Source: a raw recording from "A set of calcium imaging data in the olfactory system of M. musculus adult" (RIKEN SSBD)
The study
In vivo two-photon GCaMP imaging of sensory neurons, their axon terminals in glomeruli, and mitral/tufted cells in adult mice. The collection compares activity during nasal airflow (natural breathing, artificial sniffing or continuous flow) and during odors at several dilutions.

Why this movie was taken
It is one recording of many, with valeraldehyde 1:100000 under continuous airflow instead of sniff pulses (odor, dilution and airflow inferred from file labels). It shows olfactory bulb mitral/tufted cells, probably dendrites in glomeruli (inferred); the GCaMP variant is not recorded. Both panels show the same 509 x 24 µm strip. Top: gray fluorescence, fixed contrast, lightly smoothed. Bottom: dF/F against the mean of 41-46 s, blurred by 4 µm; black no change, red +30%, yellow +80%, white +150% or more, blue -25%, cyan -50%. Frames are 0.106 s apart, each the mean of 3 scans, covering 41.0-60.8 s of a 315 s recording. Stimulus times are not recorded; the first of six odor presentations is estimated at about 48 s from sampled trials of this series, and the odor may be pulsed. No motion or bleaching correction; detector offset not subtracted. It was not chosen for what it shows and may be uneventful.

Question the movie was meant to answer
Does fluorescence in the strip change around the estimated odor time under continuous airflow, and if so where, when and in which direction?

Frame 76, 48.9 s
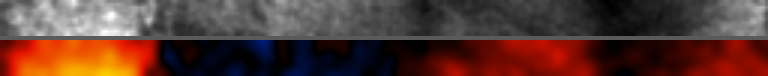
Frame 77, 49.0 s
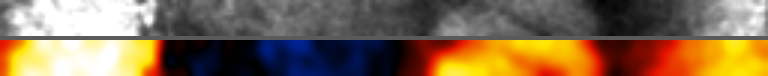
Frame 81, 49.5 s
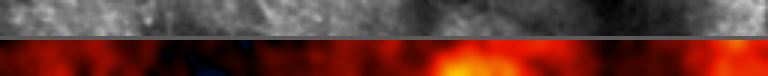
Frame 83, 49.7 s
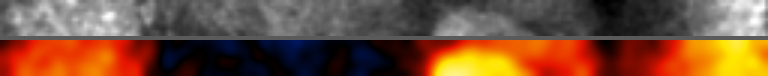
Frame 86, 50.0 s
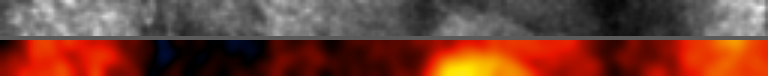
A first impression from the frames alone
Two discrete volleys about 0.75 s apart under nominally continuous airflow, then nothing for at least 10 s. Seen: the responding patches jump together at 48.9 s, fade unevenly, restart at 49.6-49.7 s, and are silent by 50.5 s with no third volley. The interval is shorter than the roughly 1.1 s spacing of the middle patch's clearest early bursts (42.5, 43.5, 44.6 s), so the volleys do not simply follow that rhythm. Inference: either the odor was pulsed or air delivery was not truly steady, or a brief steady odor was turned into a doublet by circuit feedback (burst, periglomerular or presynaptic inhibition, rebound). The second option would be rhythm generated without sniff-patterned input.

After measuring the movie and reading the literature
Odor patches fire twice, then fall silent
In one odor trial, the responding patches of a mouse's olfactory bulb lit up together, partly faded, lit up again about two-thirds of a second later and then stayed quiet; why is untested, but the odor or air reaching the nose twice would be enough.

The test that would settle this cannot be run: there is no valve, airflow or breathing trace, no other presentation and no other movie. What follows is one trial.

The movie follows a narrow strip of mouse olfactory bulb, probably mitral/tufted dendrites in several glomeruli, around an odor given under nominally continuous airflow. The first reader saw the responding patches flare twice and then go silent. The pixels confirm it. Of 32 responding column blocks, 31 show the second rise, including all 21 unclipped ones; they belong to at least three bright patches, so they are not independent.

The patches rise together at 48.9-49.1 s to dF/F of 1.1-2.2, fall to 13-41% of that near 49.5 s, rise again to 0.85-1.9 at about 49.8 s, and reach baseline by 50.5 s. The half-rise interval is 0.63-0.71 s, shorter than the 0.75 s reported. From 50.9 to 60.8 s a volley-shaped filter finds nothing above 4-7% of the first volley in the bright patches, or 14% in the noisy dark margin. A smooth decay with doubled noise never produced the rebound in 5000 simulations, and averaging three scans could only blur it.

The comparison with the middle patch is weaker. Its clear early events are 1.06 s apart, but later intervals range from 0.53 to 1.38 s, so the doublet does not break a steady clock.

The cause is inference. Restart within about 45 ms across patches that adapt differently favours shared input: two odor or air arrivals, or residual breathing. Output cells follow 2 Hz odor pulses in the nearest paper I opened (PMC9145232), and continuous clean airflow made no slow rhythm in rats. I give this about 65%. One measurement goes against its simplest form: the near patch leads the far patch by about 36 ms in the first volley and lags by about 33 ms in the second. Clipping can explain much of the lead, not the lag, so patch-specific processing must be added.

A circuit-made doublet remains at about 20%, and an ON-OFF pair at about 12%; OFF responses occurred in only 2% of responding glomerular regions in one study.

The record itself warns that odor may be pulsed. I could not reach the source paper, so whether it plots this is unknown. Next, read the five remaining presentations, then compare sensory axon terminals. The observation is solid, but its likely cause is ordinary, hence a low score.

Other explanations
1. Circuit-made doublet from steady odor (burst, glomerular or presynaptic inhibition, rebound), about 20%. For: trough depth (0.13 near, about 0.4 elsewhere), interval and order vary by patch. Against: near-simultaneous restart in separate patches; no third cycle. Not separable from patterned input without a delivery trace or axon imaging.
2. ON then OFF response to one pulse of about 0.6-0.7 s, about 12%. For: exactly two events. Against: only 2% of responding glomerular regions gave OFF responses and 87% ON in juxtaglomerular imaging (PMC3578271); here every responding patch would need both.
3. Chance bursts, motion or display artefact, about 3%. Against: 37-46 SD, 21 of 21 unclipped blocks, spatially confined.
Also tested: opposite dip in the middle patch, r -0.19 to -0.46, within its own fluctuations (null fractions 0.12-0.30). The gap is nominally anticorrelated (r -0.52 to -0.57, null fractions 0.03-0.04, uncorrected) with a 2-3% dip against an SD of 3%; no weight is given.

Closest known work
Nearest: PMC9145232 (passages opened): mitral/tufted cells couple to 2 and 20 Hz odor pulses, more than to a constant odor in about half the pairs. Same: output following repeated input. Differs: electrophysiology, natural breathing, known pulses. Left as new: only a calcium doublet in one trial labelled continuous airflow, with unknown input.
PMC3027679 (passages opened): rat, double cannulation; continuous clean airflow never induced a slow rhythm. Differs: field potentials, clean air, rat.
PMC6597857 (passages opened): mouse GCaMP6f with 150 ms artificial inhalations every 4 s; inhalation-linked responses of varied duration. My term search for 'rebound', 'biphasic' and 'second peak' found no doublet (only a reference title).
PMC3578271 (passages opened): juxtaglomerular ON and OFF responses; OFF rare.
PMC3610170 (passages opened): GCaMP2 mice, anesthetized breathing about 0.8 Hz, single breaths visible in fluorescence. Differs: natural breathing; slower than this interval.
PMC13330860 (passages opened): human bulb theta (2-8 Hz) after one sniff. Differs: field potentials, human, faster than this 1.4-1.6 Hz interval.
PMC8127944 (passages opened): mitral/tufted glomeruli track natural plumes imperfectly. Differs: natural plumes.
PMC3432043 and PMC8578712 were opened by term search but gave no match.

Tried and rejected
- Global brightness or repeated-frame artefact: rejected.
- Clipping as the cause of the dip: rejected; 21 of 21 unclipped blocks rebound.
- Smooth decay plus noise: 0 of 5000 simulations.
- Slow indicator decay joining one long response: rejected; signals rise again by 0.6-1.1 dF/F.
- A third volley: none above 4-14% of the first.
- Middle patch in antiphase: within its own fluctuations.
- Middle patch as a steady 1.06 s clock: not supported; autocorrelation at 1.06 s is 0.15 overall, 0.27 before odor, and intervals scatter.
- Strict fixed-latency common drive: not supported; near leads far in volley 1 and lags in volley 2.
- Horizontal registration during the response: unusable.

